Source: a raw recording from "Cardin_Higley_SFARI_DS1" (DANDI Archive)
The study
MeCP2 regulates gene expression; its loss causes Rett syndrome and its excess MECP2 duplication syndrome. The authors image neocortical activity in awake, head-fixed mice to compare control, MeCP2 knock-down and MeCP2 overexpression (CRISPR) groups.

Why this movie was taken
It is one of many recordings made for that comparison, not chosen for its content. Female control mouse 424. Dorsal neocortex, both hemispheres from above; orientation may be rotated or mirrored. GCaMP brightens with pooled activity of many cells per pixel; the authors corrected for blood flow. Left: fluorescence, fixed contrast, gamma 0.7. Right: dF/F against each pixel's clip mean, black -2.4%, white +4.4%, so grey levels are relative to this clip only. No stimulus listed. 200 frames, 0.3 s apart (three 10 Hz frames averaged), 0 to 59.7 s. Wheel running is intermittent (2 s means up to 10 cm/s) until about 44 s, then about zero; the face-movement index is 9 to 32 until 44 s, then 59 to 113. Limits: lines subsampled and interpolated, right panel smoothed, no motion or bleaching correction by the preparers; changes along the midline and rear veins are likely residual blood signal, mottling is noise. Scale unknown.

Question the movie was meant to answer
How does fluorescence across the dorsal neocortex vary over this minute, where, and does it relate to running or face movement?

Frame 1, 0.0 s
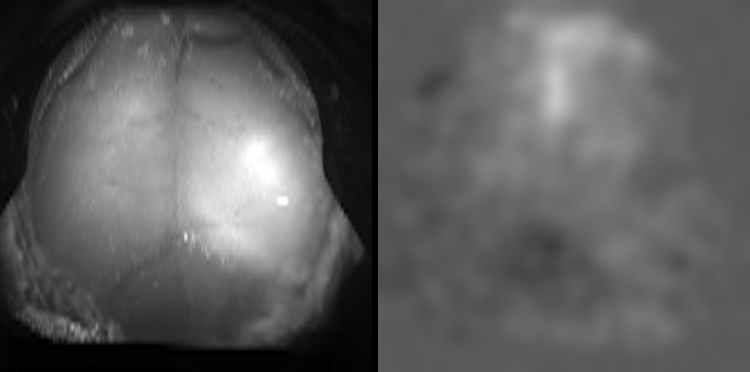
The two hemispheres of this mouse's dorsal neocortex lie side by side, with the probable frontal end narrow and the darker tissue behind the cortex probably midbrain or cerebellum. When cortical neurons fire, calcium enters through voltage-gated channels and binds GCaMP, which brightens. Each pixel pools many cell bodies and their processes, so it reports population activity rather than spikes. In other work, thalamic input and long-range cortical connections, including those through the callosum, tend to make matching areas of the two hemispheres rise and fall together, while acetylcholine and noradrenaline shift the whole sheet with arousal, running and facial movement. This minute lets us ask whether a control cortex does so as the animal passes from intermittent running to stillness with stronger face movement; it cannot by itself show what MeCP2 does.

At the start, most of the cortex sits close to its clip average, without a strong sheet-wide activation. The highest relative signal lies in medial frontal tissue and along the frontal midline, while the rear midline is slightly low. Frontal activity may contribute, but residual blood signal is likely along both midline regions. One hemisphere's brighter resting fluorescence probably reflects uneven expression, illumination or optical access, because the normalized signal shows no matching one-sided activation.

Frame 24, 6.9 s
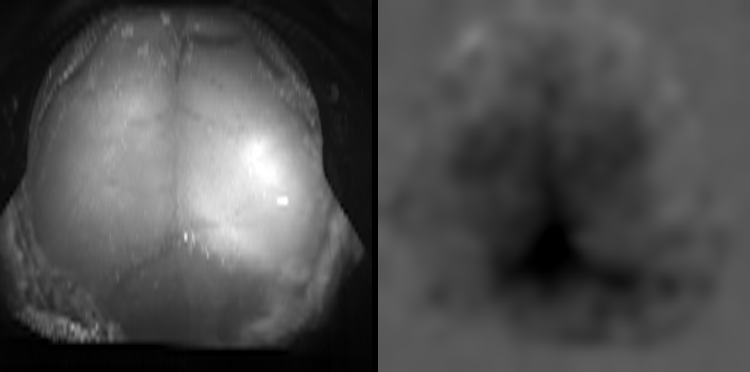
The cortex stays at or slightly above its clip average while the mouse runs, then sinks into a shared low state as the wheel slows. Running averages 8 to 10 cm/s until 6 s and 2 cm/s over the next two seconds. During the run both hemispheres flash up together at 1.2, 3.3 and 5.4 s, and at 4.5 s posterior cortex, probably visual, rises in the hemisphere with brighter resting fluorescence without a matching patch opposite. By 6.9 s, paired regions beside the midline, probably limb sensorimotor cortex, have dropped to about 1.2% below average while the lateral margins stay near it. Limb motor cortex depolarizes with running in other work (PMC5883328), so shared thalamic, callosal or neuromodulatory drive was probably withdrawn as running ended, leaving fewer neurons admitting calcium.

The three flashes are brightest along the midline and at the probable venous confluence, which climbs above +3% each time and then falls below −2% by 6.6 s. Sinus blood therefore probably adds to the flashes and perhaps to the paired dip. In mice expressing calcium-insensitive GFP, locomotion onset alone raises cortical fluorescence, probably by constricting vessels (PMC12119086).

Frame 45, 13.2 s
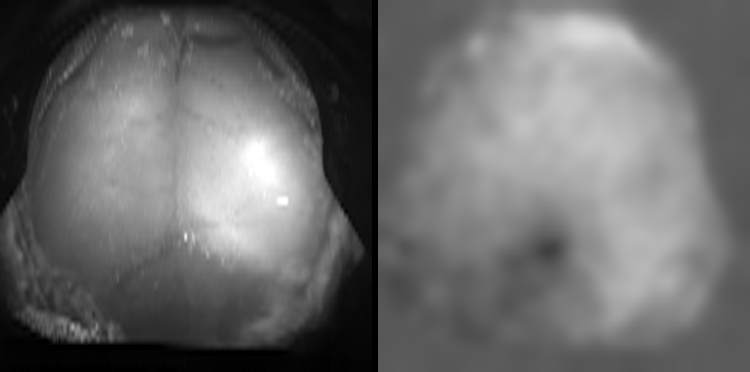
The cortex rests in its low state while the wheel is nearly still, then climbs to a broad high one as the mouse runs again. Running averages 0 to 2 cm/s from 6 to 12 s and 5 cm/s from 12 to 14 s. The low state is interrupted by a partial lift at 8.1 to 8.4 s, deepens at 9.0 s, and still shows paired probable sensorimotor dips at 10.2 s. Most cortex is near average at 11.1 s and slightly raised at 11.4 s, falls again at 11.7 s as the venous confluence and rear border plunge, then recovers. The main step comes between 12.9 and 13.2 s, when sensorimotor cortex rises from about +0.3% to above +2% on both sides. Cholinergic and noradrenergic axons across dorsal cortex are active with walking and whisking in other mice (PMC10238096); with thalamic drive, they could depolarize many neurons together at this speed. Two-second running averages cannot show whether cortex or wheel moved first.

The increase is uneven: the brighter hemisphere's posterior cortex rises more than its partner. The rise is strongest at the extreme frontal edge and reaches tissue at the rear margin, so blood volume probably adds to it. The venous confluence stays relatively low, so it does not simply follow the cortex.

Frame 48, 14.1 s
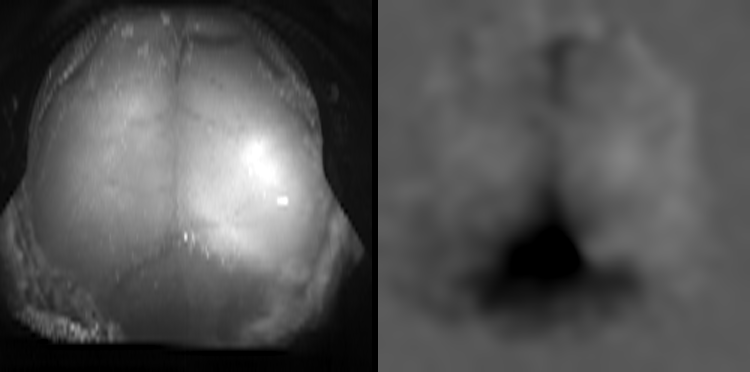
The cortex lets its broad high state collapse within about a second, and its last activity is held in paired patches, probably sensorimotor cortex. At 13.5 s the patch in the brighter hemisphere stands out over a weaker partner; by 13.8 s both are clear, and by 14.1 s they remain only slightly above average while most cortex has returned near it. Running falls from a 5 cm/s average to 1 cm/s at about this time, so drive that accompanied the bout probably ended. Neurons then pump calcium out and GCaMP releases it, while local circuits may sustain firing a little longer.

Meanwhile the probable venous confluence falls from near average at 13.2 s to below −2.4% by 14.1 s, and the drop spreads forward along the midline and sideways along the rear border. The confluence had been low before this burst and rose only briefly with it, so it is returning to its earlier level. Returning sinus blood, absorbing light beyond what the correction removed, suits this shape better than silenced neurons. It probably exaggerates the neighbouring cortical fall. The extreme frontal edge also loses most of its excess within 0.3 s, so part of its brightness was probably vascular or mechanical.

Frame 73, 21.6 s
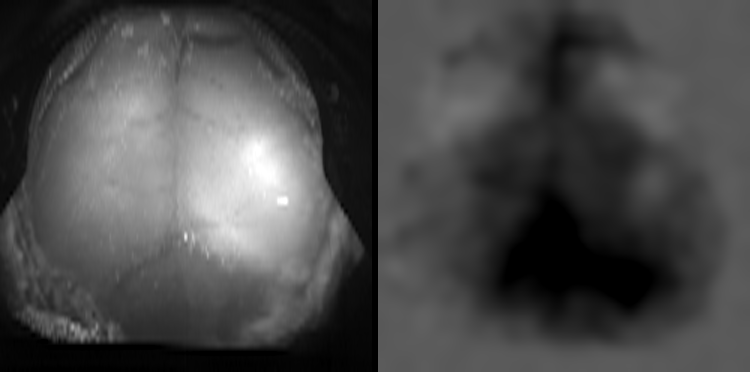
The cortex rises through another running bout, then sinks into a second shared low state when the wheel stops. The sensorimotor patches drop below average at 15.0 s and return from 15.6 s. At 15.9 s the brighter hemisphere lights up from sensorimotor to posterior cortex, at about +2%, while its partner's posterior cortex barely rises. Running averages 1 cm/s from 14 to 16 s and 8 cm/s from 16 to 18 s, so this burst comes at or just before the start of the bout. At 16.2 s much of the sheet falls with the venous confluence, yet the brighter hemisphere's sensorimotor patch stays about 1% above average, and by 16.5 s its partner has recovered. A local rise against the venous trend fits neurons admitting calcium during thalamic or callosal drive.

From 17.1 to 18.0 s both hemispheres are moderately raised, but the confluence has also climbed from below −2.4% to slightly above average, so falling blood volume probably contributes. The wheel is nearly still from 18 s, and the low state deepens to about 21 s, from the sinuses into medial and posterior cortex, probably mixing reduced firing with returning blood. Paired frontolateral areas, probably motor, stay slightly above average, so drive has not been withdrawn everywhere.

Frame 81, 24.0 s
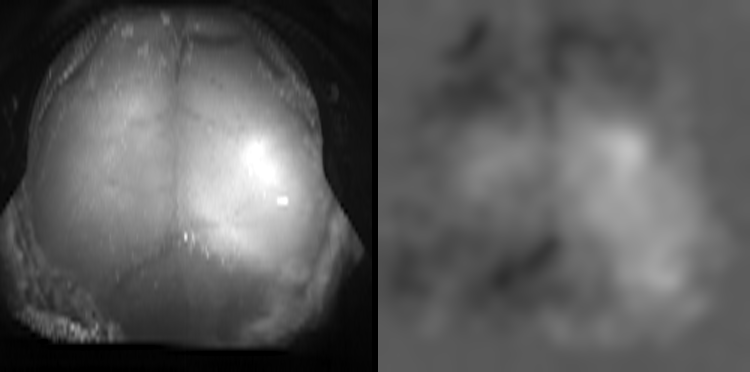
The cortex leaves its low state in two phases. From 21.6 to 23.1 s, with the wheel still, the deep deficit at the probable venous confluence slowly shrinks while medial and posterior cortex stay low, which fits blood clearing more than neurons resuming firing. Paired frontolateral areas remain near or slightly above average.

Within the next 0.6 s, both probable sensorimotor regions rise to about 1.3% above average and frontal cortex slips slightly below it. This reversal argues against one arousal signal lifting the whole sheet; thalamic or callosal drive probably shifted, letting calcium into sensorimotor neurons as frontal firing subsided. Running averages about zero until 24 s and 4 cm/s over the next two seconds, so the burst begins at or just before the bout. Whisker movement precedes walking in other mice (PMC10238096), and preparation or early limb movement could do the same here.

By 24.0 s the hemisphere with brighter resting fluorescence rises further, with peaks in sensorimotor and posterior, probably visual, cortex, while its partner's sensorimotor patch weakens slightly. One-sided drive could do this, but stronger GCaMP expression over background would also enlarge its normalized response. The thin low line left along the opposite rear border suggests a vein, so some asymmetry may not be neuronal.

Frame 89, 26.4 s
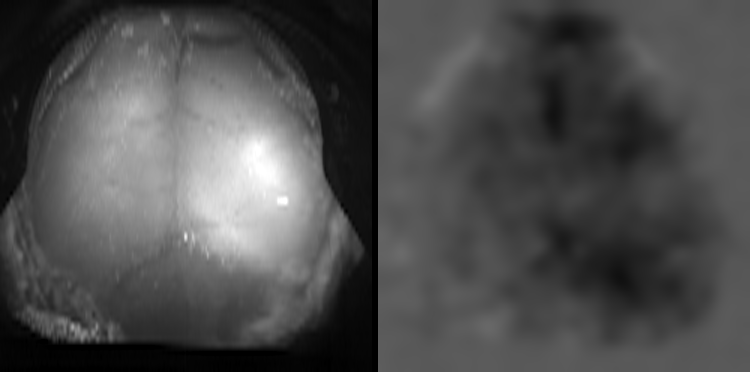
The cortex holds its sensorimotor burst through a short run and loses it as the wheel stops, then falls into a third low state, this time lopsided. At 24.3 s the posterior, probably visual, peak weakens while the stronger sensorimotor patch persists. At 24.6 s both hemispheres rise again, with that patch still about 2.3% above average. It shrinks to a small focus by 25.2 s and is almost gone at 25.5 s. Running averages 4 cm/s from 24 to 26 s and about zero afterwards, so drive linked to the bout probably ended, with neurons clearing calcium as firing fell.

By 26.1 s frontal tissue and the brighter hemisphere's posterior cortex are low, and by 26.4 s the hemisphere that rose more has also fallen further, to about −1.5% against −0.8% opposite. Swings that are larger in both directions favour unequal GCaMP signal or optical access over purely one-sided drive.

The venous confluence drops at 24.3 s but is nearly 2% above average at 24.6 s, faster than slow blood clearing allows, so a fast blood pulsation or a small brain displacement probably contributes. Thin raised lines along both frontal margins, opposite a dark frontal edge, fit either, so the low state may not be all reduced firing.

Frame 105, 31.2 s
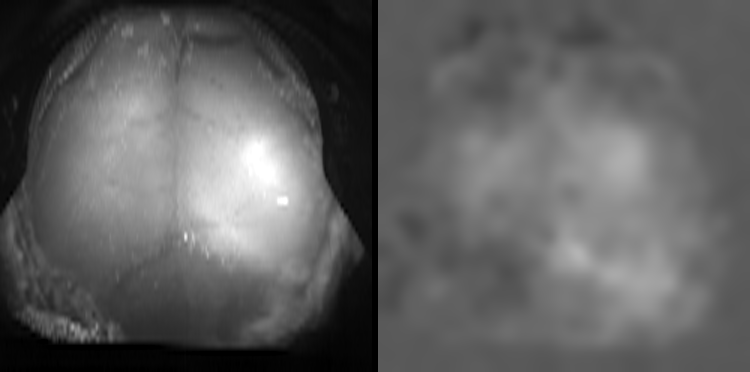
The cortex stays low for several seconds while the wheel is still, then enters another sensorimotor-weighted high state as the mouse starts to run. Most of the sheet briefly recovers near average at 27.9 s while the frontal midline and rear sinuses remain low. Frontal cortex and the midline then fall about 1.5 to 2.4% below average by 28.5 s. At 28.2 s the brighter hemisphere's sensorimotor patch still sits near average between dark sinuses, so neuronal signal and vessel signal can part.

From 28.8 to 30.3 s the vascular deficit fades gradually, as if blood were clearing. Running averages zero until 30 s and 5 cm/s from 30 to 32 s. Within the same two seconds, from 30.6 to 31.2 s, paired probable sensorimotor regions rise clearly, more strongly in the hemisphere with brighter resting fluorescence, while frontal tissue stays near or slightly below average. This resembles the burst at 24 s, which also came with a run, and fits thalamic or callosal drive letting calcium into limb sensorimotor neurons.

That hemisphere's posterior cortex also rises, but its brightest band follows the rear border that was darkest at 28.8 s, so reversing blood volume probably inflates it. The opposite posterior cortex stays near average.

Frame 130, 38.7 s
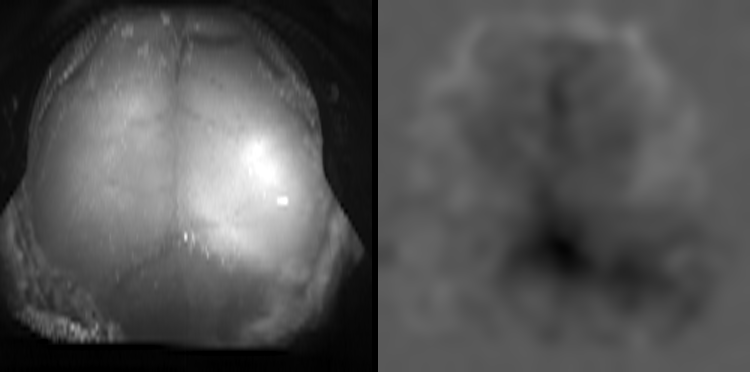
The cortex stays mostly at or above average through the longest run of these frames, in repeated surges, and sinks again when the wheel stops. Running averages 3 to 6 cm/s from 30 to 38 s and about zero afterwards. At 32.4 s both hemispheres are raised, including frontal and posterior cortex that lagged at 31.2 s, as if arousal-linked drive had recruited more neurons; by 33.6 s most tissue is near average. At 34.8 s the frontal edge and anterior midline plunge while the venous confluence barely changes, so front and rear vessels do not share one blood signal.

Paired sensorimotor patches return at 35.4 s with frontal cortex still near or below average, and at 35.7 s the whole sheet rises, sensorimotor cortex reaching about 2%. A smaller sheet-wide rise follows at 36.9 s, and the brighter hemisphere's patch lasts to 37.5 s. Recurring thalamic or callosal drive during running fits this. The confluence flashes to about 3% at 32.4, 35.7 and 36.9 s, so reduced blood absorption probably inflates each surge.

By 38.7 s the confluence and rear border are deeply low and medial cortex slightly low, while lateral cortex stays near average. This sinus-centred pattern resembles 21.6 s, also after running stopped.

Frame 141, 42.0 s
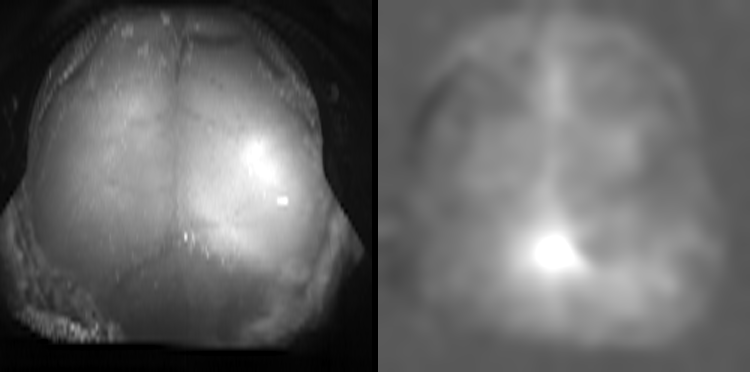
The cortex sinks further into its fourth low state while the wheel is almost still, then swings in two steps to a broad high state as a new run approaches. Between 39.3 and 40.2 s the venous confluence, midline and rear border fall below −2.4%, and most cortex drops with them. A lateral, probably sensory, patch in the hemisphere with brighter resting fluorescence falls least, so firing there probably persists.

At 40.5 s sensorimotor cortex on both sides is briefly back near average, but at 40.8 s the sinuses darken again and frontal cortex falls about 1.6% below average. A swing this fast in both tissues points to a shared vascular or mechanical component. Both hemispheres are above average by 41.4 s, fitting shared arousal-linked or thalamic drive. Running averages 1 cm/s from 40 to 42 s and 6 cm/s from 42 to 44 s, so this rise comes at or just before the bout.

By 42.0 s the confluence exceeds +4.4%, a swing of at least 6.8 points in 1.2 s that far outstrips the cortical rise. The cortical surface shows no comparable sideways shift, so sudden venous emptying, perhaps with exertion, fits better, though movement toward or away from the camera remains possible.

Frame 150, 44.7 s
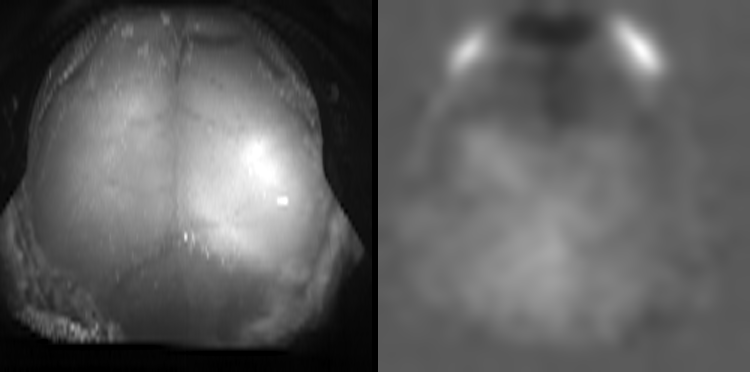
The cortex stays in a broad high state through the run and drops toward its clip average as the wheel stops. Running averages 6 cm/s from 42 to 44 s and 1 cm/s over the next two seconds. Sensorimotor cortex remains at least 1% above average until 44.1 s and peaks at 43.2 s, near 2% in one hemisphere and 2.7% in the brighter one. Arousal-linked or thalamic drive during running fits this, with blood probably adding to it.

The venous confluence falls from above +4.4% to about +2% at 42.6 s while the brighter hemisphere's sensorimotor patch stays raised, so neurons there are probably still admitting calcium. It exceeds +4.4% again by 43.2 s and nearly so at 44.1 s. These quick repeats favour pulsing blood volume over a single venous emptying. By 44.4 s both confluence and cortex have largely faded.

At 44.7 s the frontolateral margins flare as a mirrored pair around a dark frontal edge. They lie at the rim of the window, and face movement is increasing at this point, so contracting jaw or face muscles pressing on the head or brain may produce them. Medial and posterior cortex rise only modestly, so the switch has not yet brought a strong sheet-wide activation.

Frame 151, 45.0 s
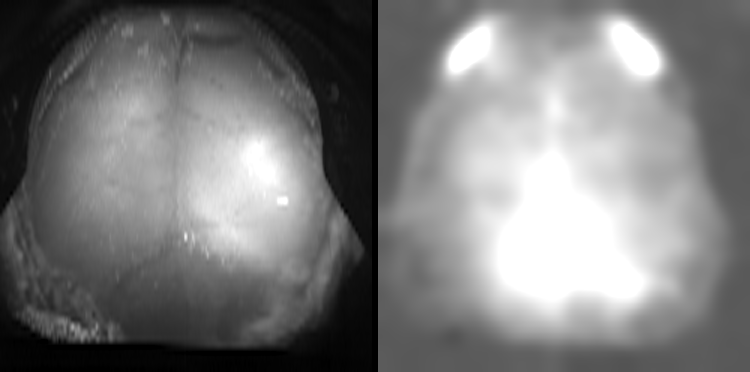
The cortex swings into a strong sheet-wide high state within 0.3 s, as the mouse stops running and its face movement increases. Sensorimotor cortex jumps from about 1% to above 3% on both sides, and most of both hemispheres, including lateral and frontal cortex, rises clearly above the clip average. An arousal-linked or facial-motor drive could do this by making many neurons fire and admit calcium together; cholinergic and noradrenergic axons across dorsal cortex are active with whisker movement even without walking (PMC10238096).

The largest rise, however, is a wedge far beyond +4.4%, about 9% at the probable venous confluence, that spreads over medial posterior cortex and forward along the midline. The tissue behind the cortex also rises. This pattern favours a sudden fall in sinus blood as a large contributor, perhaps from a postural change or straining. A small brain displacement may add to it, but the cortical surface shifts sideways far too little to make the wedge. The mirrored frontolateral flares strengthen at the rim of the window and the dark frontal edge largely disappears, which may have a separate, mechanical cause. Neuronal firing is more plausible in lateral cortex, away from these vessels, but its share cannot be separated here.

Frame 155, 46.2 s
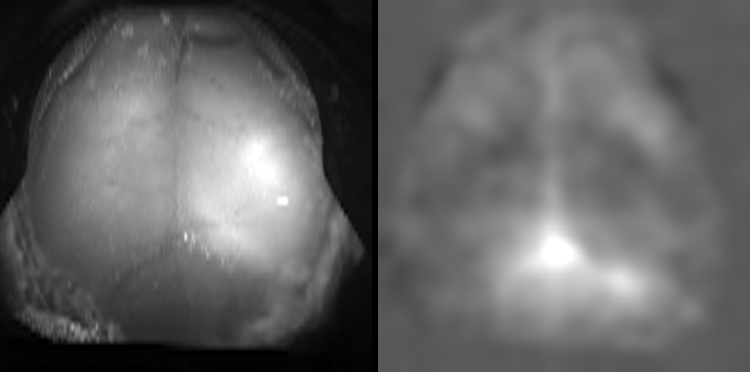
The cortex holds its sheet-wide high state until 45.3 s, then loses it over about 0.9 s, with the last cortical signal kept mainly in paired frontolateral patches. Probable sensorimotor cortex falls from above 3% to about 1% at 45.9 s and near average at 46.2 s, while both patches stay about 1% above it, slightly more in the hemisphere with brighter resting fluorescence. They lie away from the midline, so they could be orofacial motor or sensory areas still admitting calcium during the stronger face movement. Their position is only a guess, and the dark margins beside them leave room for a mechanical effect.

The frontolateral flares vanish by 45.3 s while the cortex is still at its peak, so their cause is separate from the central wedge's; a brief movement probably made them. The wedge instead shrinks gradually back to the probable venous confluence, which still exceeds +4.4%, as expected if sinus blood is refilling alongside falling neuronal activity. The wheel is now still, so the cortex is falling after running has ended, as in the earlier bouts.

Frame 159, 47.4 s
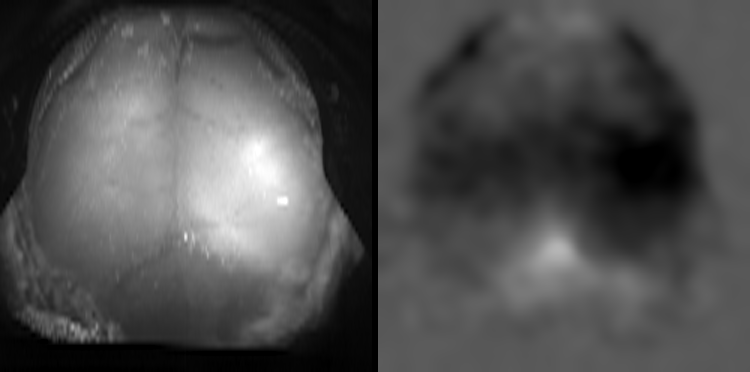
The cortex falls into a fifth low state, this time centred on its probable sensorimotor areas rather than its sinuses. A shallow dip crosses both hemispheres at 46.5 s while the frontolateral patches are still slightly raised. By 46.8 s those patches have faded, and by 47.4 s the hemisphere with brighter resting fluorescence has a lateral focus reaching about −2.4%, with a weaker partner opposite.

The venous confluence is shrinking but still 2% above average, so sinus darkening cannot explain this low state as it might earlier ones. Loss of the thalamic or arousal-linked drive that accompanied running, leaving fewer neurons admitting calcium, is more plausible: every earlier low state also came with the wheel stopped or nearly so. Yet arterioles in other work dilate strongly around locomotion (PMC7556878), so incompletely corrected blood from the 45 s burst could deepen it. The frontolateral margins darken at the same time, for reasons the movie does not show.

The mouse is now still but its face-movement index averages about 100, far above its range during running. Strong face movement alone therefore does not hold this cortex in a high state.

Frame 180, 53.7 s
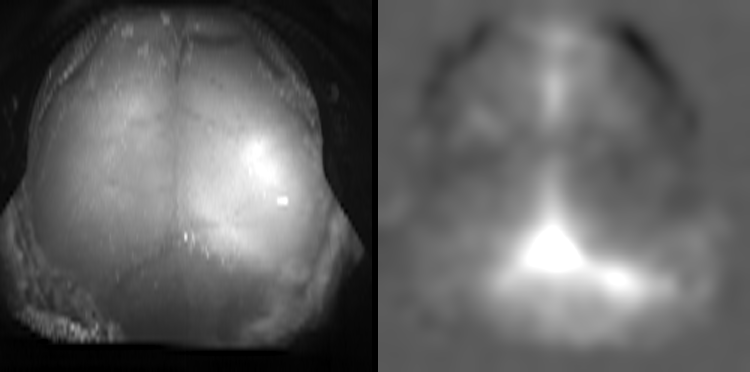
The cortex stays in a shallow, shared low state for about four more seconds, then drifts back to its clip average without a new sheet-wide activation. The deep lateral focus has mostly lifted by 48.6 s, so that part of the loss was brief. At 50.4 s small paired frontolateral patches stand nearer average while medial cortex stays low, perhaps orofacial neurons briefly admitting calcium; they fade by 51.6 s. This long low state fits weak thalamic or arousal-linked drive during stillness, despite strong face movement, and sensorimotor cortex sits roughly where it did during earlier pauses in running. Lingering dilation from the 45 s burst becomes a less likely main cause by 51.6 s.

By 52.8 s most cortex is near average. The venous confluence stays above average throughout, jumping by one to two points between frames, and climbs beyond +4.4% by 53.7 s with the midline and one rear border, while lateral cortex barely changes. Reduced sinus blood can therefore brighten much of the 45 s wedge's territory without strong cortical firing. The frontolateral margins stay dark throughout. The cortical surface shows no lasting sideways shift, so a changed posture or local blood volume is possible, but neither is shown.

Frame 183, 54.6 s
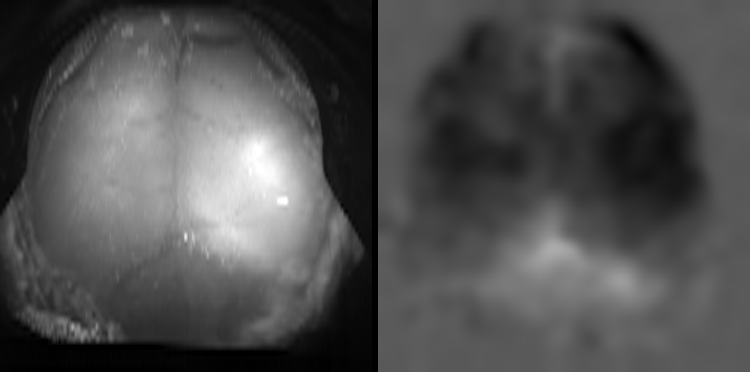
The cortex sinks into a sixth low state within 0.9 s, again centred on paired, probable sensorimotor areas. Both hemispheres dip below average by 54.0 s and keep falling; by 54.6 s the lateral region of the hemisphere with brighter resting fluorescence is about 1.8% below average, with a slightly shallower partner opposite. Posterior cortex stays nearer average. Withdrawal of shared thalamic or arousal-linked drive could do this, as neurons admit less calcium and pump out the rest.

The venous confluence drops in the same frame, from above +4.4% to about +1%, so blood or movement probably contributes to the first step. It then rebounds to almost +4% at 54.3 s while the cortex stays low, weakens again, and remains above average, so sinus darkening alone cannot explain the cortical fall. That alternation is too quick for sinuses slowly refilling; pulsing blood is likelier, and breathing, faster than these frames can follow, may appear as such flicker. No strong cortical burst came just before, so this low state does not need dilation left by one, though other vessel dilation remains possible. The mouse is still not running and its face movement stays strong, so neither visibly drives this change.

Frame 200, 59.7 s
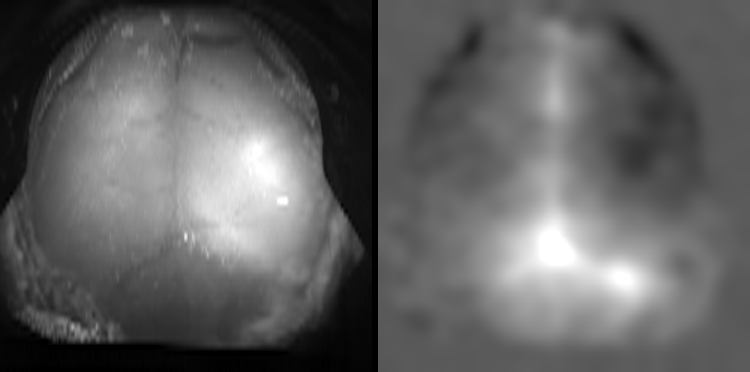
The cortex reaches the bottom of its sixth low state at about 55.5 s, recovers close to average by 57.0 s, and ends the minute without another sheet-wide activation. At the trough, the lateral sensorimotor focus in the hemisphere with brighter resting fluorescence drops below −2.4%, with a shallower partner opposite. Both lift substantially within 0.9 s, as renewed thalamic or callosal drive could do by letting calcium back into neurons.

The venous confluence also dims at 55.5 s, brightens by 57.0 s and weakens with the cortex at 58.8 s, so blood or movement may contribute to both. At 59.7 s they part, as the sinuses surge beyond +4.4% while a focal sensorimotor dip persists.

After running stops, the cortex thus mostly sits at or below average despite strong face movement, with sensorimotor cortex averaging about −0.7% and −1.0% on the two sides, close to its level in earlier pauses. This is what a running-linked state predicts. The face index now far exceeds its value during running, so it probably reports a different behaviour, perhaps grooming. Uncorrected bleaching could lower this late baseline slightly, but not produce second-scale dips.

